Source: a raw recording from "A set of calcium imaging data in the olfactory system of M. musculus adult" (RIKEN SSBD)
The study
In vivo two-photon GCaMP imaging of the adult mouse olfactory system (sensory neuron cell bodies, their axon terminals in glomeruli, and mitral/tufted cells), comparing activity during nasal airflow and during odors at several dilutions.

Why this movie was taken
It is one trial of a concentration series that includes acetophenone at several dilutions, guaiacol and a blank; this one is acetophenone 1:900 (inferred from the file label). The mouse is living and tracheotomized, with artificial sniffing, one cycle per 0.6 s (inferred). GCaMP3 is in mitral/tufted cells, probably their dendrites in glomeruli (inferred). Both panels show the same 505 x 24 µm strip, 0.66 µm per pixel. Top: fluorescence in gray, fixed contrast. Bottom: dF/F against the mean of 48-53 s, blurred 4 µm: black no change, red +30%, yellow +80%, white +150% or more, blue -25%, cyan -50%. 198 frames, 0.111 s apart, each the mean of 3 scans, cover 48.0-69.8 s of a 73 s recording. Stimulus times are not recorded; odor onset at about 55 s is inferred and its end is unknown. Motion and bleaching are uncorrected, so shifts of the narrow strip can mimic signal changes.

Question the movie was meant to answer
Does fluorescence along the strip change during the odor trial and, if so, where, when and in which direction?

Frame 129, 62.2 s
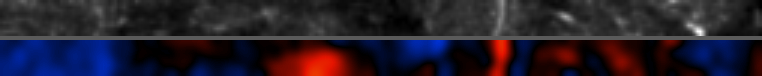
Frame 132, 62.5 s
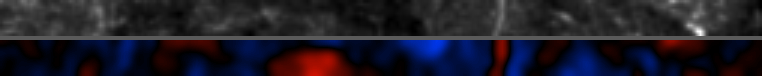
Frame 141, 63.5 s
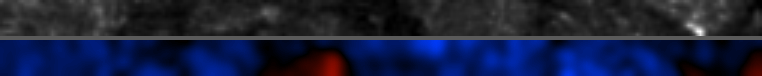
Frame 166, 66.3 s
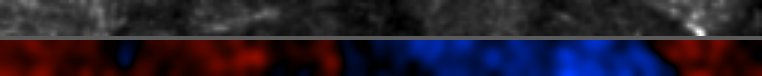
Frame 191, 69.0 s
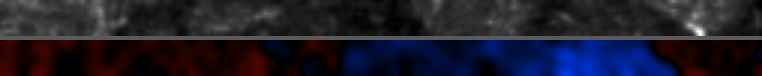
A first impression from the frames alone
The after-effect has opposite signs in two strongly excited patches. Seen: the third patch's core reaches about +150% and stays high at least as long as the large patch. After the odor it never undershoots and keeps a positive residue of about +10-15%, while the large patch goes to about -10 to -20%. Inferred: the after-effect is set by the glomerulus or its receptor type and is not a fixed consequence of excitation strength. This also argues against bleaching by bright activity as the cause of the undershoot. Candidates are receptor-specific adaptation, slow odor clearance from a sensitive receptor, or different local inhibition.

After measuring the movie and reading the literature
Patch without resting sniff rhythm shows no dip
After an odor ends, strongly excited patches of one mouse's olfactory bulb usually dip below rest, but one patch that has no visible sniff rhythm at rest did not dip in any of three trials, and the small glow it keeps at the dose first examined is mostly one thin strip.

What is missing comes first. Only one patch lacks a resting sniff rhythm, in one mouse with one trial per dilution, and there is no imaging of sensory input. The cause is therefore untested, and the claim covers 15 patch-by-trial events in one strip.

Seen: with acetophenone 1:900 the third patch and the large patch are comparably excited (+115% and about +100%) and decay at similar times. The large patch then stays 6-15% below rest while the third returns to about zero. The claimed +10-15% residue is a thin arc, +9% falling to +5%; the whole patch ends at +0.5%. The contrast is 'undershoot versus none', not opposite signs of two patches. Motion is about 0.1 real pixel. Averaging three scans trims sniff amplitude by 6%. The blurred, pedestal-laden dF/F compresses the dim patch, but gray units give the same ordering.

The third patch undershot in 0 of 3 excited events, the others in 10 of 12. The third patch alone has no resting sniff rhythm (0.006 against background 0.004; large-right 0.051). After 1:900, large-right loses its rhythm (0.002) while the unexcited left patch keeps it. Across 15 events the after-effect tracks the change in rhythm (rho 0.85; 0.82 without the third patch), not peak response (0.12).

Against a simple version: resting amplitude alone is a poor patch-level predictor (-0.40, p 0.14; -0.22 without the third). In 2 of 10 undershooting events rhythm did not fall. The dip exceeds the resting sniff trough, so tonic drive must be assumed. Dim patches dip less (-0.64). The strong block correlations at 1:900 and 1:2700 (-0.91, -0.92) come from 3-4 glomeruli and reverse inside the large patch at 1:100 (+0.70).

The reader's inference, a fate set by glomerulus or receptor, is not supported as a fixed rule: large-right goes from -14% at two weaker doses to +2% at 1:100, where its response fades during the odor and the rhythm persists. A glomerulus-specific property remains possible for the third patch. The reader is right that general bleaching does not cause the undershoot. At 1:100 the third patch keeps +9%, decays slowly and is weakly sniff-locked, so lingering odor is plausible there; at 1:900 there is no sniff-locked sign of it in the arc.

Nearest paper opened: PMC6597857 states that suppression in mitral/tufted calcium signals is detectable only over sufficient ongoing activity. PMC13066794 reports inverted post-odor activity in glomeruli. What is left is the post-odor pairing of dip and lost rhythm, with 8 of 10 events for it. The probable source paper could not be read.

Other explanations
(a) Glomerulus- or receptor-specific after-effect (the reader's claim), about 20%. For: the third patch is consistent, 0 of 3 undershoots, and 'top' and large-left undershoot in 3 of 3 each. Against a fixed sign: large-right goes -0.14, -0.14, then +0.02 at 1:100. The floor itself may be receptor-dependent.
(b) Slow odor clearance in a sensitive glomerulus. For the 1:900 residue about 10%: the arc has no sniff rhythm after odor (0.002). For 1:100 about 50%: +0.09, decay 1.7 s against about 0.5 s, weakly sniff-locked (0.014-0.021 against 0.003), but about 150 degrees from its phase during odor.
(c) One process with a slow calcium tail explains the 1:900 residue, about 60% for that part. For: thin arc; order +0.04, +0.07, +0.165 at 1:2700, 1:900, 1:100. Against: guaiacol gives +0.04 in the same arc without strong excitation, so the two lower doses may be drift or neighbouring light.
(d) Dim patch on a pedestal, so a dip is hard to see, 20%. For: F0-after-effect rho -0.64 across patch-events and -0.72 across blocks at 1:900. Against: no F0 relation in dF/F inside the large patch (0.05, 0.29); in gray units there -0.37 and 0.02.
(e) Motion, bleaching, clipping, frame averaging: under 5%.

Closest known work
Nearest: PMC6597857 (opened, passages only). Artificial inhalation, GCaMP6f in mitral/tufted cells; says detecting suppression clearly depended on baseline activity, and that the decrease is apparent only when ongoing activity is high. Same: floor principle. Left as new: post-odor rather than during inhalation, glomerular patches, and the pairing of undershoot with loss of sniff rhythm, in one mouse.
PMC13066794 (opened, passages only): in mouse bulb glomerular dendrites, OFF responses are anticorrelated with ON responses for seconds. Same: inverted aftereffect. Differs: population vectors; resting rhythm not used in the passages read.
PMC4585128 (opened, passages only): after 30 s odor, M/T glomerular responses fall while nerve stimulation still works, pointing to the periphery. Differs: evoked responses, 1 min or more later.
PMC7378796 (opened, passages only): sniff-locking is common and variable across glomeruli.
PMC3610170 (opened, passages only): M/T GCaMP2 and sniffing; no matching after-effect in the passages read.

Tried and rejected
Motion: simulated shifts too small. General bleaching: unexcited patches do not fall. Response size as predictor: rho 0.12 in 15 patch-events, 0.12 and -0.06 in blocks at 1:900 and 1:2700, though 0.48 (p 0.02) at 1:100. Resting sniff amplitude as a sufficient predictor: fails at patch level and at 1:100. Basal brightness: not excluded across patches (-0.64). Residual odor at 1:900: no sniff rhythm in the arc. Averaging of 3 scans: lowers sniff amplitude only about 6%, equally everywhere. A 1:100 rebound in the third patch near 62.6 s (core 0.46 to 0.71) was seen in one trial and not pursued.

